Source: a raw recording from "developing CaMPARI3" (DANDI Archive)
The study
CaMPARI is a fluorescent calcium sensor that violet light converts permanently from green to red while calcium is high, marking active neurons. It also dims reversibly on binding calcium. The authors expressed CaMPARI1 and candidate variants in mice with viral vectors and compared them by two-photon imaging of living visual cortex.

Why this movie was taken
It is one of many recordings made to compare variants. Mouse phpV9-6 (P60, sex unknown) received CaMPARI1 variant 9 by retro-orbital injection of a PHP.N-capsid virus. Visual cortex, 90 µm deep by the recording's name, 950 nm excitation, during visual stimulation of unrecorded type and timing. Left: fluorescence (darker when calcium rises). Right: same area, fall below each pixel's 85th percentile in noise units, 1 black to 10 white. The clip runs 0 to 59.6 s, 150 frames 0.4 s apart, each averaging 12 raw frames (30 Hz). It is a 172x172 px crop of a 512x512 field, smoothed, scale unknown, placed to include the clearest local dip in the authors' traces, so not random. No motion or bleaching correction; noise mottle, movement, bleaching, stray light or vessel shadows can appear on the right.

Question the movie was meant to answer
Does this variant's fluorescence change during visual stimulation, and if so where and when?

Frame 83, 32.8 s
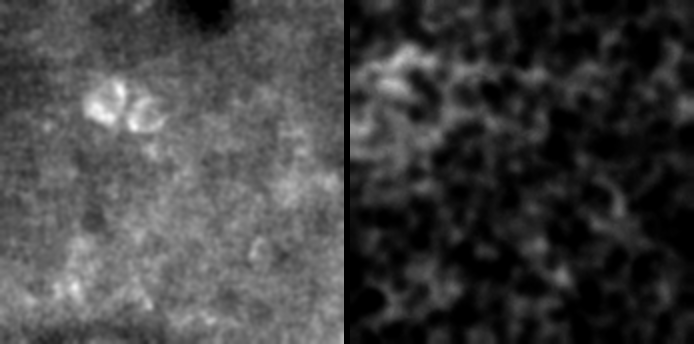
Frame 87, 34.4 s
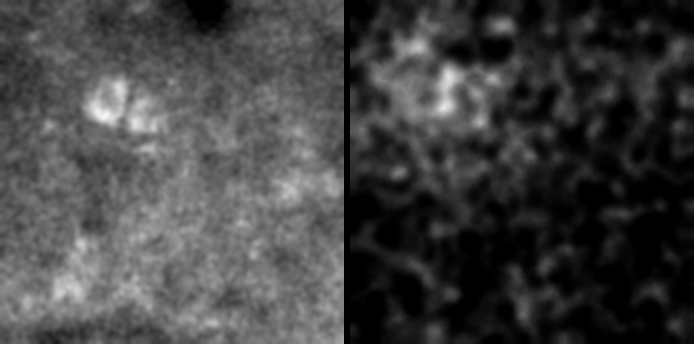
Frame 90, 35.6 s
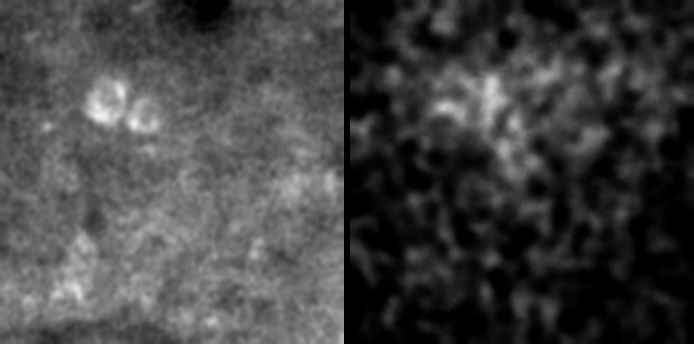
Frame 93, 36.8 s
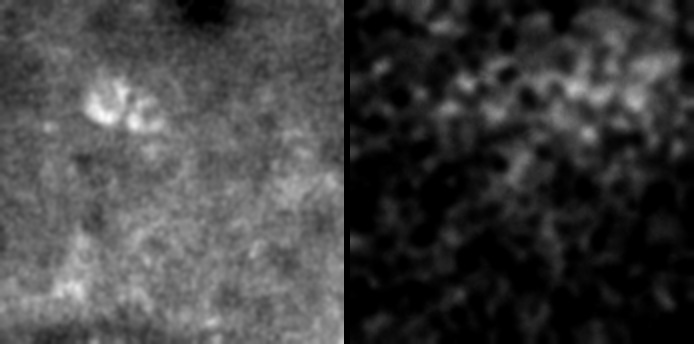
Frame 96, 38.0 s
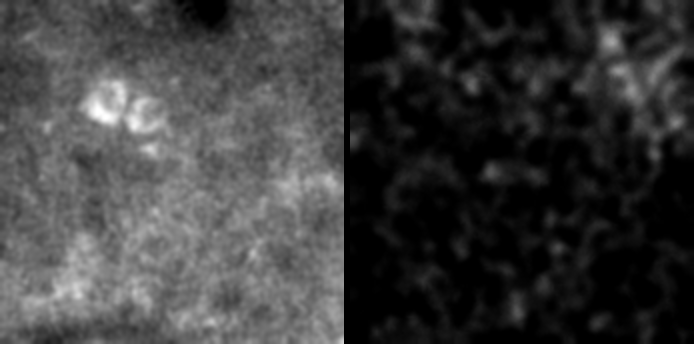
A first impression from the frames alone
A reversible patch of about 5% dimming crosses the tissue and takes in both somata in turn. Seen: falls build beside the first cell by 32.8 s, cover that cell by 34.4 s and the second by 35.6 s, lie beyond both by 36.8 to 37.2 s, and are nearly gone by 38.8 s, while the cell outlines stay in place. The lower tissue stays quieter. Established: bleaching neither reverses nor travels, and a whole-plane focus shift should not arrive in sequence. Neuronal waves are far faster than this. Inference: a slow calcium wave (glial, or an aberrant wave after viral sensor expression) or an absorber moving above the plane. A wave at this pace would be unexpected in this assay and could be mistaken for a visual response.

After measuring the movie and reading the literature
A dark patch glides across living visual cortex
In one of six one-minute clips, a dim patch about 50 micrometres wide slid once across mouse visual cortex at about 20 micrometres per second, darkening two cell bodies in turn, but one colour channel cannot show whether it was a slow calcium wave or the shadow of something drifting above.

CaMPARI darkens when calcium rises, so a dark patch moving across cortex could be a travelling wave of activity or simply something passing in front of the light. The tests that would separate these (a calcium-insensitive colour, an image above the plane, the full field) cannot be run here, so the cause stays untested.

The event itself is real, and it was seen once, in 1 of 6 movies. From about 32 to 39 s a dim patch enters at the left edge, covers one cell body, then its neighbour, and leaves on the right. Minima follow in order: neuropil 33.2 s, first soma 34.8 s, second soma 35.6 s, far neuropil 37.2 s, each 5-6% deep, of which about 2% is a whole-field dip. The tissue moves by no more than 0.15 pixel. Timing is close to planar (R2 0.96) at 33 px/s; 18 quiet windows show nothing similar. Frame averaging and smoothing cannot create this travel, though they can hide cell texture. With the field size published for this kind of recording (about 300 µm), it moves at about 20 µm/s and measures about 58 by 43 µm.

Its speed matches aberrant calcium microwaves in hippocampus after viral indicator expression, and its depth is normal for CaMPARI1. But those waves are 200-300 µm wide, and the authors found none in neocortex in more than 20 mice.

Three observations lean towards a shadow. One smooth moving patch that dims everything by the same fraction fits down to noise. The dip is symmetric in time, whereas 4 of 5 dips elsewhere recover more slowly than they fall. In another mouse a moving dip leaves lasting brightening behind it. The body would have to lie close above the plane, such as a blood cell in a surface vessel or fluid beneath the window (inference).

None is decisive. The baseline offset is unknown; in raw percent the somata dim more than their surroundings; one comparison dip has the opposite asymmetry; apparent speed doubles along the path; and no absorber is visible.

None of the five other movies, one from the same mouse, has a clean repeat, but each is one selected minute. A visual response is unlikely: the laboratory's published gratings do not sweep the map.

I put a moving shadow at about 45%, a neuronal calcium wave at 33%, and other causes at 22%. The label 'artefact' marks the leading reading, not a proven one. The practical point is that with a sensor that darkens on activation, a passing shadow and a response can look alike in cell traces.

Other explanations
1. Slow calcium wave in neurons and neuropil, possibly a viral-expression 'microwave' (about 33%). For: right sign and a normal size (published CaMPARI1 visual peaks median about -10%); 2 of 2 somata and neuropil join; about 20 µm/s lies inside or near the 5-25 µm/s of hippocampal microwaves. Against: about 50 µm, not 200-300 µm; that paper saw none in neocortex in more than 20 mice; no cellular texture above noise (spatial residual SD 1.16%, null 0.59-1.54%); 0 of 5 repeats. Not excluded.
2. Astrocyte or other glial wave (about 8%). For: slow speed (established knowledge). Against: neuron-directed capsid (established knowledge); somata dim like neuropil; PMC387267 cites earlier work that unprovoked astrocyte events do not spread as waves.
3. Vessel dilation or flow change shading tissue (about 7%). Against: the path follows neither visible vessel; it lasts about 3 s.
4. Stimulus response sweeping the retinotopic map (about 4%). The lab's published stimulus is 4 s drifting gratings with 4 or 8 s gray; 9640 frames fits 40 trials of 8 s (inference). Against: gratings do not sweep the map; 1 event in 60 s; patch too small.
5. Spreading depolarisation, focus shift, bleaching (about 3%). Against: small, brief, fully recovering; image stays put; bleaching is slow and monotonic.

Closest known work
Nearest, PMC11265795 (opened, passages): AAV-driven indicator microwaves in mouse hippocampus, 5-25 µm/s, spatially confined, irregular. Same: speed, slow confined travel, viral sensor. Differs: 200-300 µm diameter, hippocampus, none in V1 or somatosensory cortex in more than 20 mice. Left as new, only if this event is calcium: one small wave-like event in neocortex.
PMC9871923 (opened, passages): CaMPARI1 vs CaMPARI2 in V1, same kind of imaging; no travelling patch in passages read.
PMC6202339 (opened, passages): CaMPARI2; calls CaMPARI1 kinetics slow; nothing on waves in passages read.
PMC11782206 (opened, passages): injury-evoked cortical calcium wave through neuropil and somata; massive, long, followed by depression, unlike this.
PMC387267 and PMC2424136 (opened, passages): cortical astrocyte calcium in vivo; no matching patch.
PMC9899252 and PMC10213453 (opened, passages): systemic AAV indicators in cortex; no travelling wave in passages read.
PMC5550430 (abstract only, not opened): focal V1 seizures; far larger events that start as standing waves.
No paper on drifting shadows in two-photon imaging was searched for.

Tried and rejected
Motion and focus: shifts within 0.15 px, sharpness unchanged. Chance: 18 quiet windows give neither the ordering nor the amplitude; it is the only large event the detector found in this movie. Whole-field fluctuation: subtracted using lower tissue; sequence remains. Soma/surround contrast: falls about 10% in both somata, fits calcium and shadow alike. Fluorescence-versus-dip regression gives an implied offset of about 112, but the Gaussian fit hardly depends on offset 0-180, so it does not decide. Time symmetry: 4 of 5 comparison dips recover more slowly, 1 of 5 faster; weak. A lead/trail overshoot test in a check crashed on a print error and is not used. A check's speed for 15980125 is not used because plane fits were poor.

